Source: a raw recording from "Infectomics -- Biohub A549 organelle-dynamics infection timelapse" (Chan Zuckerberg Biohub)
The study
The archive films live A549 human lung adenocarcinoma cells carrying fluorescent organelle reporters, in 3D over time on Mantis, a combined label-free and light-sheet microscope, uninfected or infected with Zika or Dengue virus. With this marker set, the listed conditions are Dengue virus at MOI 5 (well B4, 9 fields) and uninfected control (well C3, 9 fields).

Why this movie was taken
It is one control field of many, the comparison for the infected wells; no virus or vehicle was added. It was not chosen for what it shows and may be uneventful. Top panel: fluorescence, green = H2B (nucleus), magenta = CAAX (plasma membrane). Bottom panel: label-free phase of the same field, one plane. No channel reports infection. 0.201 µm per pixel; 44 frames, 27.9 min apart, from 4.5 to 24.5 h after the other wells were infected (taking the archive's hours post perturbation as the first frame). Fluorescence is a projection that may not span the cells' whole depth, shown at gamma 0.7 with fixed contrast; the brightest parts can saturate. Bleaching, drift and focus are not corrected. Fields of one well can overlap, so they are not independent replicates.

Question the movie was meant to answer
How do the nuclei, plasma membrane, shape and behaviour of uninfected A549 cells change, if at all, over about 20 h of imaging?

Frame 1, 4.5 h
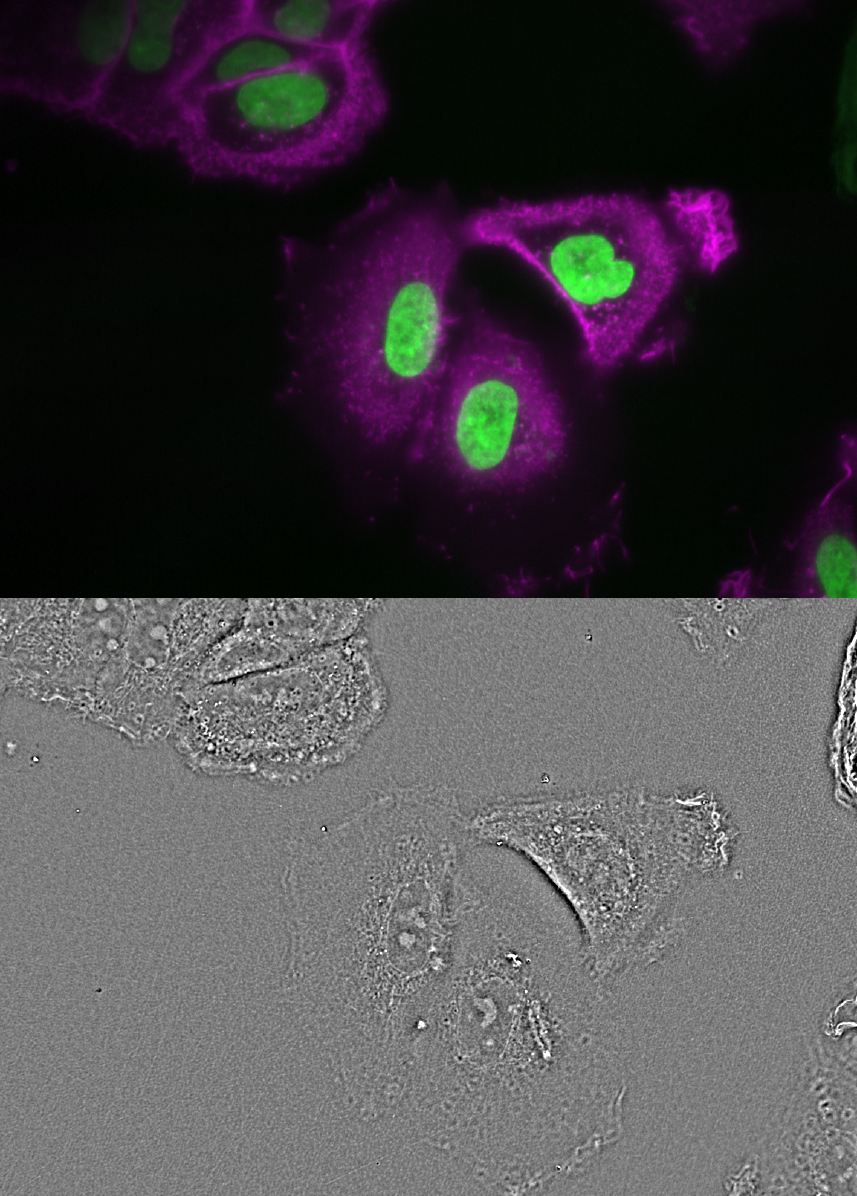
These are A549 cells, a lung adenocarcinoma line that grows as adherent, motile epithelium. H2B, a core histone, marks chromatin, so its signal reports nuclear shape and would show chromosome condensation at mitosis. CAAX, a lipid-anchored membrane tag, outlines the cell surface and also labels some internal membranes. With no virus added, the film tests what ordinary growth, migration and imaging do over 20 h, the baseline for judging Dengue effects.

All the clearly visible nuclei are in interphase, with smooth outlines and decondensed chromatin, and phase contrast shows nucleoli in several. The culture is sparse. One group forms an epithelial island, where CAAX is bright along contacts because two membranes lie side by side there, while three central cells are only loosely associated. Two of these are spread so thin that their lamellae hardly register in CAAX, though phase shows their margins reaching well beyond the brighter cell bodies. The third is polarized: a smooth concave edge, probably held taut by contractile actin, lies on one side, and a folded, CAAX-rich ruffle on the other suggests active protrusion. Its nucleus is deeply notched into two unequal lobes, a shape common in cancer lines and not in itself a sign of death. H2B brightness differs between cells, probably through unequal expression or depth.

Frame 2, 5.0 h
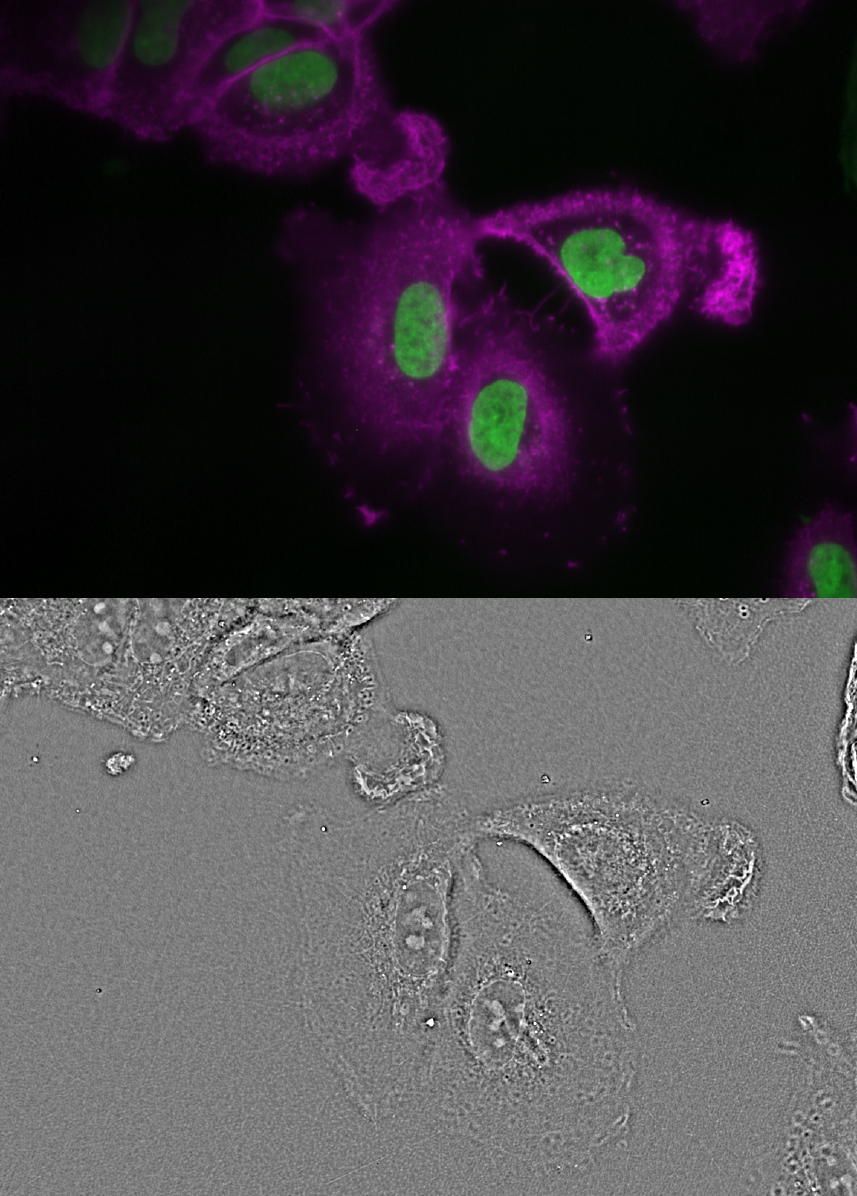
An island-edge cell has probably pushed out a new protrusion in under 28 minutes. A crescent of folded, CAAX-rich membrane, dense in phase, now stands beyond its free margin and almost touches the neighbouring spread cell. Such ruffles usually form when branched actin pushes the membrane up faster than adhesions anchor it, so this one may be exploring. The cell of origin is inferred from a faint connecting lamella.

The polarized cell keeps its axis: a ruffle still stands on the same outer side, about 10 µm further along the front, which supports active protrusion there, while the opposite edge stays taut and concave. Fine membrane threads now cross the gap from that edge, either retraction fibres or filopodia. In the lower spread cell, the ruffled fringe at the far margin has largely subsided.

The lobed nucleus keeps its notch, and all visible nuclei stay in interphase. H2B dims together in the brightest nuclei, more likely from bleaching than chromatin change.

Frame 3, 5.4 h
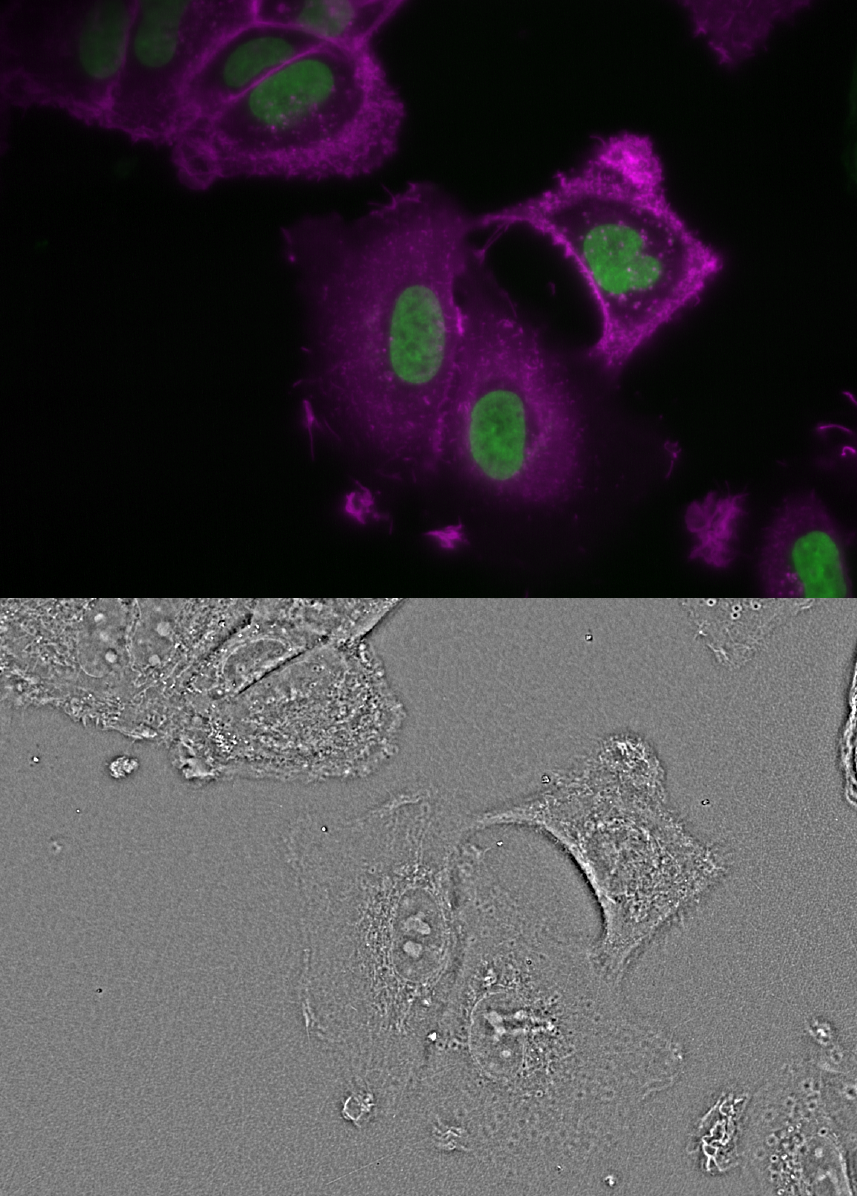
The polarized cell has switched its main protrusion within one interval. The broad ruffle on its outer side has collapsed, leaving a pointed corner with fine spikes and a straighter margin, while CAAX-rich folds now crowd a new lobe at the adjacent corner. Competition between fronts for a limited pool of Rac and branched-actin activity may explain this; alternatively, each front may end itself, since in A431 carcinoma cells Rac-driven protrusion is followed locally by Rho activity and retraction (PMC10724141). Neither marker here reports these signals. The opposite edge stays concave and apparently under tension, and the notched nucleus has moved only a few micrometres, so the front has turned faster than the cell body.

The island-edge cell has lost its crescent, but its own free margin has broadened by several micrometres, suggesting the crescent was partly reabsorbed into an advancing lamella. The lower spread cell extends a thin lobe roughly 9 µm outward, tipped by a small ruffle, and ruffles flare at other free margins, including one beside the lower-corner cell. Visible nuclei remain in interphase.

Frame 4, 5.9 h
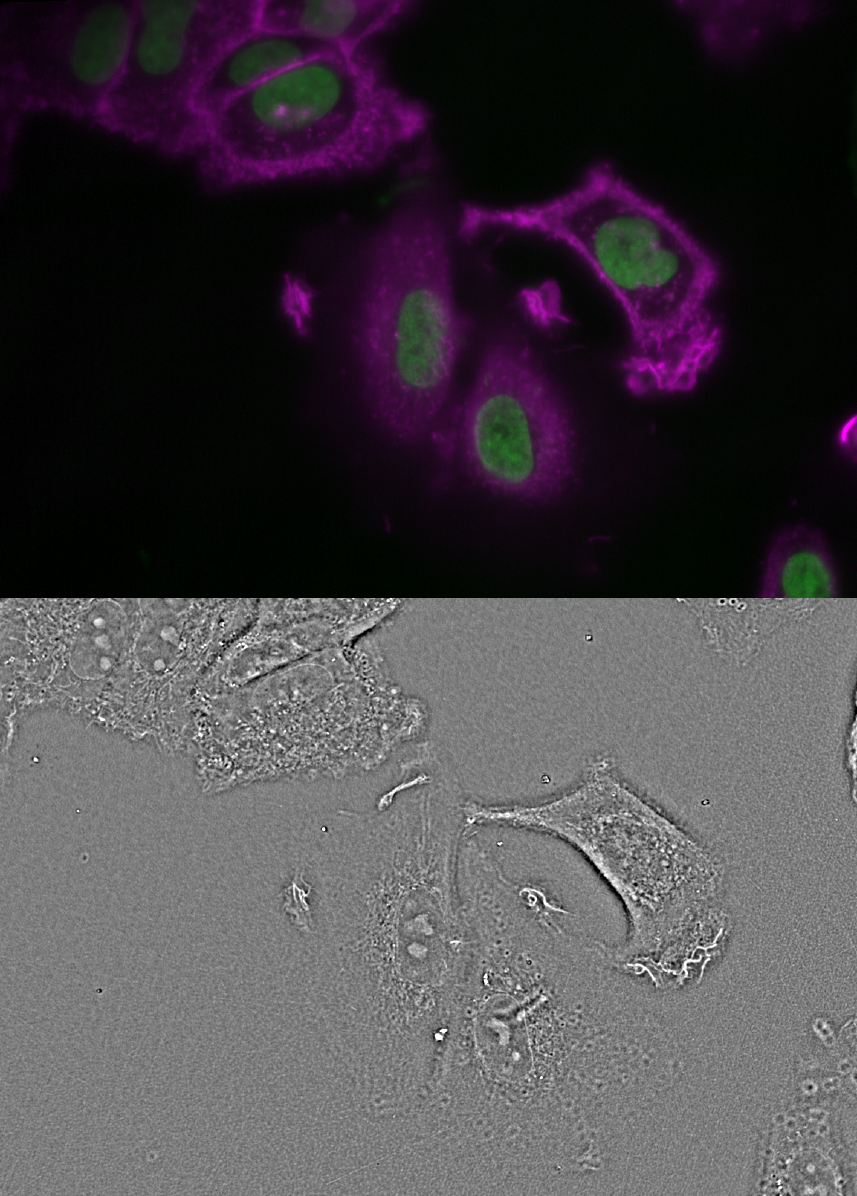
The polarized cell has redirected its protrusion again, this time to the opposite end. The folded lobe of 5.4 h has withdrawn to a pointed corner, and a CAAX-rich ruffle, also ridged in phase, has spread from the far corner of the taut edge. The arm toward the upper spread cell is now a thicker stalk. Two reversals in under an hour suggest a searching cell without a stable front. Its nucleus has moved only about 2 to 3 µm and keeps its notch.

The spread cells also shift their ruffles: those at their far margins have gone, while new ones stand on the upper cell's outer flank and in the concave gap, where the lower cell's thin lamella probably lies. The island-edge cell extends a lobe about 4 µm, and thin membrane from the upper spread cell seems to reach toward it, perhaps an early contact.

The spread cells' narrower CAAX outline is probably defocus, since phase still shows broad lamellae. Visible nuclei remain in interphase.

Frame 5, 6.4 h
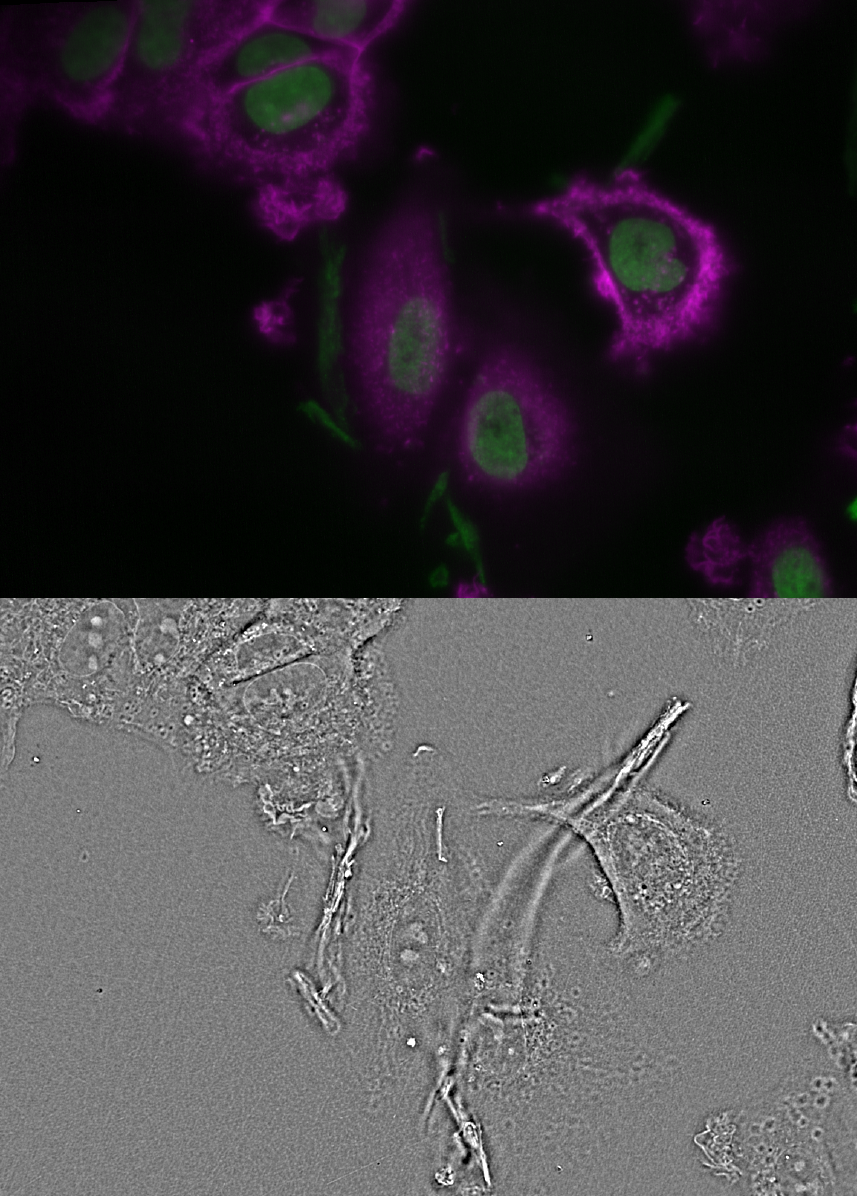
The cells are still switching fronts without settling on a direction. The polarized cell has lost the ruffle at the far end of its taut edge and spread its outer flank into a rounded, finely fringed lamella, while its arm toward the upper spread cell thins to a thread in CAAX. The taut edge persists, now with a small bulge of folded membrane. Its nucleus has moved only about 2 µm and keeps its notch.

The island-edge cell has withdrawn its lobe and pushed a ruffled one out along another side, roughly 12 µm into the gap. The upper spread cell's thin lamella no longer reaches it and ends in a small curled fold, so any contact at 5.9 h was brief. The lower-corner cell has also raised a ruffle. The one in the concave gap has gone, while the one on the upper spread cell's outer flank has shifted but persists.

Stiff fibres that fluoresce with H2B but lack CAAX now lie around and across the cells; they are probably autofluorescent debris, not chromatin. Visible nuclei remain in interphase.

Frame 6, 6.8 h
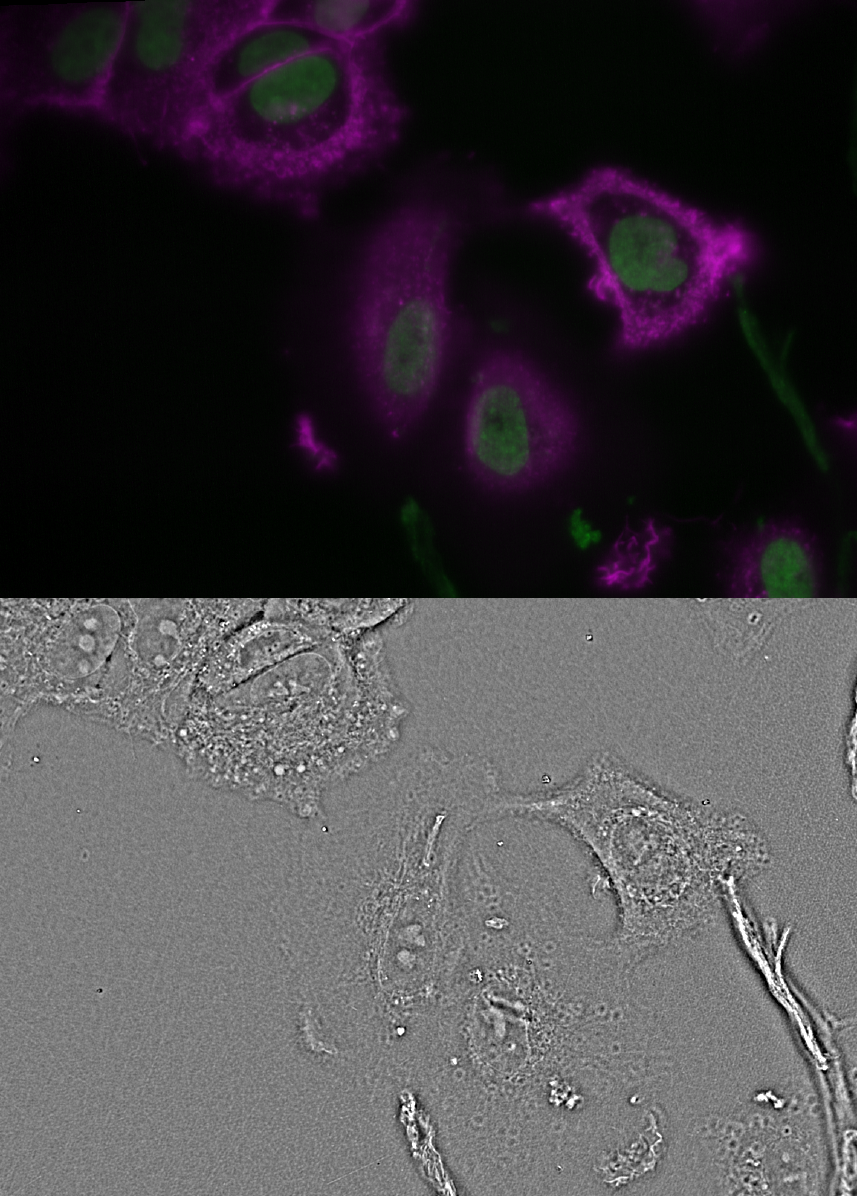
The island-edge cell has turned exploratory ruffling into spreading. The ruffled lobe it held at 6.4 h is gone, and a flatter, spiky lamella now reaches toward the spread cells, about 5 µm wider on the outer side, probably because new adhesions anchored the sheet instead of letting it fold back. A few bright granules now lie behind its margin in phase; they could be macropinosomes from the collapsed ruffle or lipid droplets.

The polarized cell has narrowed its rounded flank into one pointed, CAAX-rich corner and withdrawn folds from the end of its taut edge. Its nucleus stays nearly in place, so it still reshapes more than it travels. In phase, its arm meets the upper spread cell's thin lamella, a probable but unproven contact.

That spread cell probably raised the new ruffle at its far lower margin. Most fibres have disappeared or shifted by tens of micrometres, supporting loose debris. Visible nuclei remain in interphase.

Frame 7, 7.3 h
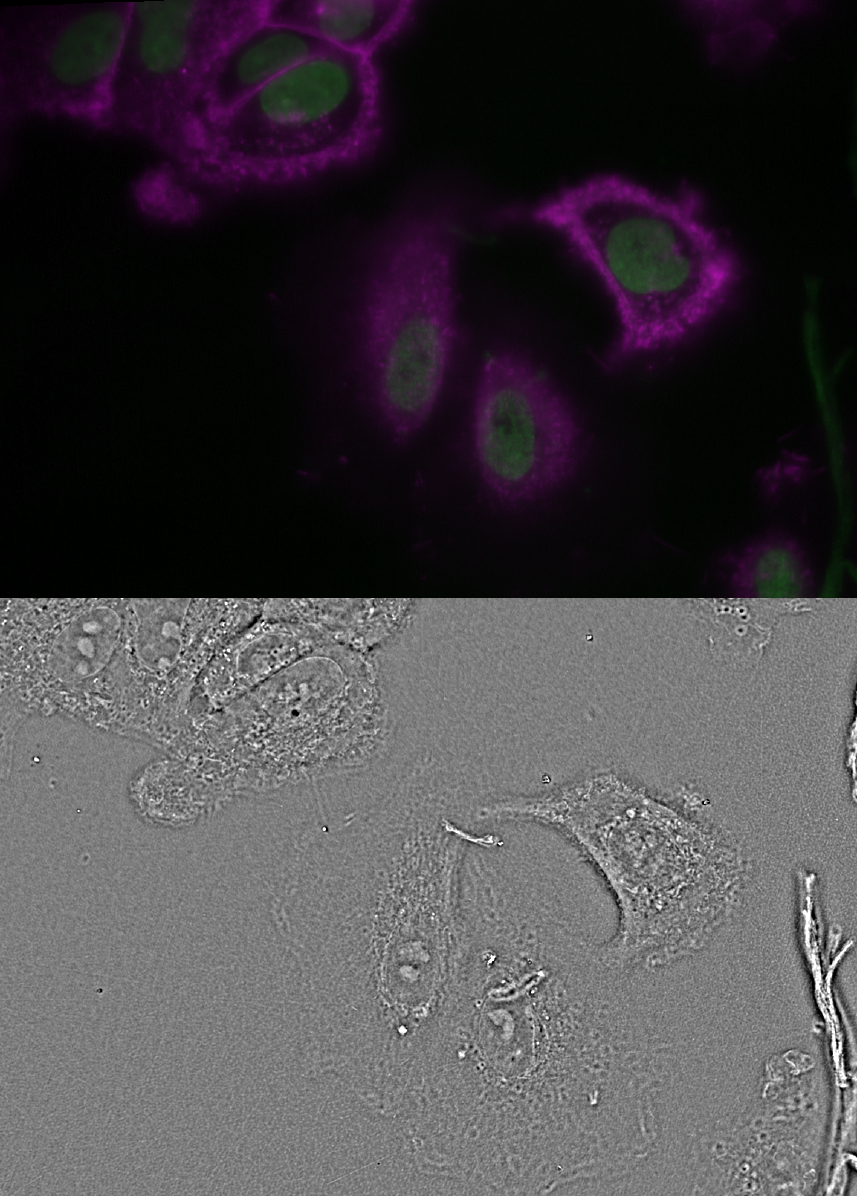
The island-edge cell has given up its newly spread lamella and put out a different protrusion. The margin facing the spread cells has drawn back by roughly 4 to 7 µm, leaving a thin line in phase that is probably a retraction fibre. Meanwhile a rounded, CAAX-rich lobe has grown about 9 µm from its opposite flank, beside the neighbouring island cell. In phase, its neck seems continuous with the island-edge cell. The 6.8 h lamella was therefore less firmly anchored than I suggested, and contractile pull probably detached it.

The polarized cell has absorbed the folds along its taut edge, which is smooth again, and its pointed corner has eased back into a broader, rounded outer flank with one small ruffle. Its notched nucleus has barely moved, so still no net migration.

The far ruffles around the spread cells have subsided, while phase still shows broad, fringed lamellae beneath; the lower-corner cell has raised a new ruffle. Visible nuclei remain in interphase.

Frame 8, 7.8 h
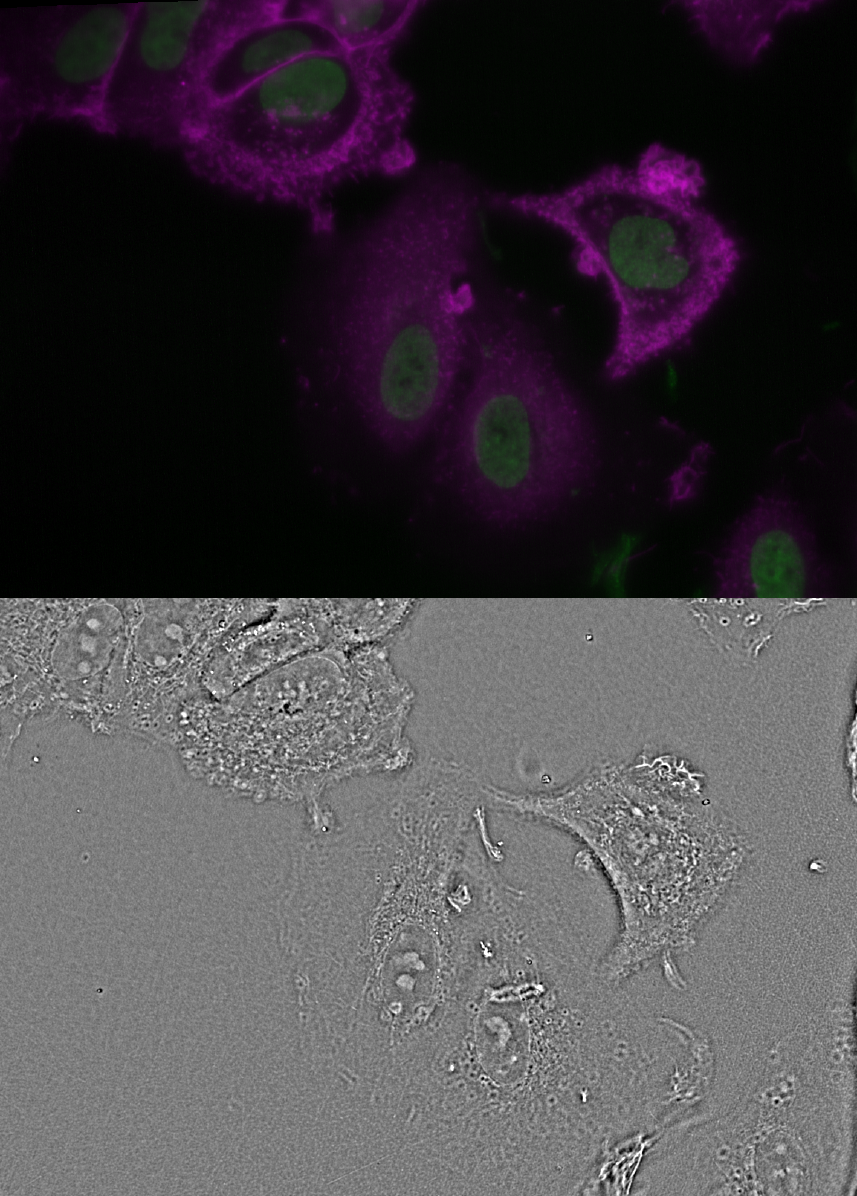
The island-edge cell has reversed its protrusion again. The rounded lobe beside its island neighbour is gone, and the margin facing the spread cells has advanced about 5 µm, with a CAAX-rich ruffle at its corner and a narrow stub below. It now nearly meets the upper spread cell's thin tip, though contact isn't certain. Losing one front as another grows fits competition for a shared pool of actin regulators and membrane.

The polarized cell has enlarged the small ruffle on its outer flank into a folded crown, dense in phase, and extended a tapered corner about 4 µm at the end of its taut edge. A small membrane bulge has reappeared on that edge. Its notched nucleus stays nearly in place, so there is still no net migration.

A ruffle stands between the spread cells, and a curved one has appeared toward the lower-corner cell, probably at the lower spread cell's margin. The spread cells' wider CAAX outlines and crisper nuclei probably reflect better focus, not spreading. Visible nuclei remain in interphase.

